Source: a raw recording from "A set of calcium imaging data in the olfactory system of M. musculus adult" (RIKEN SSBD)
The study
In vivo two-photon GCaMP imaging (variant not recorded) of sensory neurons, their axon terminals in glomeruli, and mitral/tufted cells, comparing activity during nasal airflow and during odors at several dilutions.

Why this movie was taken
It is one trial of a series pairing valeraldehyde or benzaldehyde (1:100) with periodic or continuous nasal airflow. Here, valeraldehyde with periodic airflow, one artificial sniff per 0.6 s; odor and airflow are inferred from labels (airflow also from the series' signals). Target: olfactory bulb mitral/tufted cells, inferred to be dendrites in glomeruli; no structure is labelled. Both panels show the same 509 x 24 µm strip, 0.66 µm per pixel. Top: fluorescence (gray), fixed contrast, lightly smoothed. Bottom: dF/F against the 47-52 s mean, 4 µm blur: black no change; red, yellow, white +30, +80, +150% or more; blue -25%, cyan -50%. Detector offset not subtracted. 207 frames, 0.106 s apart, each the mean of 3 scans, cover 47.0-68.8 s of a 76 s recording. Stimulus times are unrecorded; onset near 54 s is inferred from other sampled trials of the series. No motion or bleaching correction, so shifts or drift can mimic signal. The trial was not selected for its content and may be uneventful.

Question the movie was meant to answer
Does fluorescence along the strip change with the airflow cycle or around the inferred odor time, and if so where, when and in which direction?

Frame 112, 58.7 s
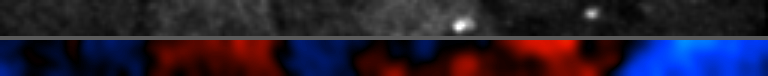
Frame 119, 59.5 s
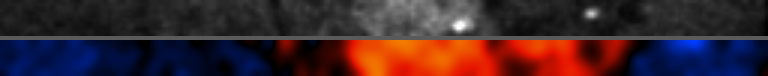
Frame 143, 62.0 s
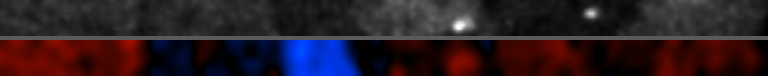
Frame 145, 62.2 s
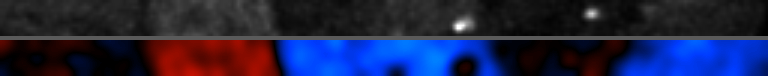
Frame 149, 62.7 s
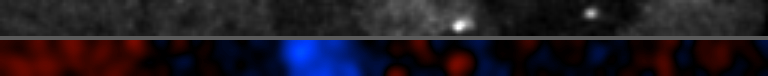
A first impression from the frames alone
Suppression appears beneath the odor pulses before the odor pattern ends, then outlasts it by about 8 s. Frames: the segment most excited at odor onset is already below its pre-odor mean between pulses at 58.1, 58.7 and 59.4 s, while neighbors still show the odor pattern. When the last pulse ends near 60.1 s it sits 22-28% below, and it is still 5-15% below at 68.8 s. Earlier notes treat this mainly as an after-effect of odor removal. The sheets suggest instead a slow suppressive process that builds during the odor and is unmasked when odor drive stops. Adapted axons, presynaptic GABA-B or dopamine inhibition, or a calcium-activated afterhyperpolarization could do this (inference). The reported replicate argues against drift.

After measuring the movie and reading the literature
Glomerulus dips below rest during and after odor
In one patch of mouse olfactory bulb that an odor strongly excites, the signal sinks well below its resting level for several seconds after the odor in all six trials, and with one odor under pulsed airflow it has already sunk there while the odor is still on, but for the odor in this movie the early dip is small and not clearly separate from dips in neighboring patches.

The test this claim most needs, a clean estimate of the level beneath the valeraldehyde pulses, did not hold up. My template method failed its controls, and the model comparison was unfair to the rival. Varied odor duration, axon imaging and pharmacology are not in the movies examined. What follows is what remains.

Segment C barely follows airflow before the odor and responds most strongly of those traced, to +96%. After the odor it falls to about -29% and recovers with a time constant of 4-6 s in the two valeraldehyde periodic trials. A post-odor dip in C appears in 6 of 6 trials. This part is solid: edges are sharp, the dip is uniform across the segment, spots in 118/119 are stable, and neighbors do not share it.

The reader's stronger point is that suppression is already there during the odor. In this trial the per-sniff minimum does slide from +51% to -14 and then -19% before the last pulse has ended. Minima late in the odor are below pre-odor minima in 3 of 3 valeraldehyde trials (p = 0.011, 0.0003, 0.018). But unexcited neighbors also dip between pulses. C's extra shift is only 1-5 points in 118 and 119, and zero or negative in 116. C's mean per sniff stays slightly above rest, then drops abruptly after the last pulse. So a brief inhibition in each sniff plus a separate offset suppression explains valeraldehyde nearly as well as gradual build-up. Benzaldehyde with continuous airflow (112) shows no clear trough below rest.

Benzaldehyde with periodic airflow gives the clear case, in 2 of 2 trials. C is briefly excited, stops pulsing, and lies at -25 to -33% from about 58 s while E still pulses with odor. Odor removal then changes C hardly at all. In those trials, suppression plainly precedes offset.

The cause is untested. Segment D, in the same two trials, loses its airflow response late in the odor and regains it near 64 s. Loss of odor and airflow responses together suggests failing sensory input, but presynaptic inhibition or dendritic afterhyperpolarization remain.

The nearest opened paper, PMC13066794, reports inverted responses lasting seconds after odor in the same type of dendrites; PMC8059884 reports adapting and biphasic input during odor. What may be new is only the joining of the two: the after-suppression already at depth before offset, in two trials of one odor, from one strip and probably one animal.

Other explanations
1. Phasic inhibition between odor pulses plus a separate suppression beginning at offset (about 40% for valeraldehyde). For: neighbors that do not undershoot afterwards dip between pulses as deeply as C in 116; C's mean per sniff stays at or above rest until the last pulse; 112 shows no raw trough clearly below rest. Against: benzaldehyde trials 114/115, where offset adds nothing.

2. Lateral inhibition from neighbors. Against: in 118/119 neighbors are back near or above normal soon after offset while C stays low for seconds. GABA-B or dopamine inhibition of axon terminals counts as reduced input and cannot be separated.

3. Calcium-activated afterhyperpolarization in mitral/tufted dendrites. Fits C (dip follows the largest excitation). Less natural for D's lost and abruptly restored airflow response. Not excluded.

4. Light spilling from neighbors. Pre-odor regression of C on B and D gives small coefficients in 118/119 (-0.19 to 0.06) and the dip remains after correction (p = 0.02, 0.0007). In 116 the coefficients are unreliable (0.77, 0.11) because the pre-odor signal has little variation.

5. Bleaching or drift: unlikely, given sharp edges, stable spots in 118/119, recovery and replicate. Local hemodynamic or pH darkening is not formally excluded.

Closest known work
Nearest: PMC13066794 (opened): mouse mitral/tufted glomerular dendrites and locust neurons; responses after a 5 s odor are inverted relative to the odor response and last seconds. Same: excitation, then long suppression. It notes adaptation and synaptic depression as possible contributors and favors circuit mechanisms. Left as new: only that, in two benzaldehyde trials here, the suppressed level is reached seconds before offset; I read passages, not the whole paper, so it may appear there.

PMC8059884 (opened): glutamate input to these dendrites can adapt or be biphasic (3.5% of glomerulus-odor pairs) during odor, more adaptation at high concentration, and suppression below baseline often occurs in glutamate and calcium together. This already covers excitation followed by suppression, so the build-up is a known kind of event. Its suppression window ends 500 ms after odor.

PMC4585128 (opened): habituation for minutes after 30 s odor, attributed to sensory neurons. Tests later responses, not a below-rest level.

PMC13116878 (opened): resting glomerular activity depends on sensory neuron firing and airflow, so lost input can lower it.

PMC7335155 and PMC6397952 (opened): antagonism and concentration-change coding; related only loosely. Lecoq 2009 and Inagaki 2020: seen only as citations.

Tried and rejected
1. Template estimate of the floor beneath each pulse. It looked like strong support (118: +47 falling to -25%; 119: -26% by the end) but failed its controls. It returns floors of -18 to -60% for segment 116 D and 112 E with an outside template, although 116 D does not undershoot and its troughs stay well above rest. A simulated step at offset also gives implied floors of about -11 to -18 +/- 8-10% before the last pulse. Withdrawn as evidence.
2. Model comparison (floor low before offset preferred by BIC in 3 of 3 valeraldehyde trials). The step model was not allowed any between-pulse inhibition, so it loses to any dip below rest, including neighbor-like dips. In 116 its pulse train also missed the last pulse. Not a fair test; withdrawn.
3. Matched-latency overlay of the last and earlier falls: compatible with build-up (0.3 s after peak -16/-17% v -8 to -15%) but too short, before the next pulse rises, to exclude an offset step.
4. Gray-panel dF/F: about twofold larger than color, used only for shape.
5. Spot centroids unreliable in 112 and 114-116 because surrounding segments change brightness.
6. The file ends at 68.8 s, so the proposed fit to 76 s and variation of odor duration could not be done.

Processing: frames average three scans and the color panel is blurred by 4 um. Averaging makes brief troughs shallower and cannot create a trough below rest; blur could mix neighbors near edges, but C was measured inside its edges and the dip is uniform across it. The color scale's cyan end was inferred, which affects values below -25% by a few points.

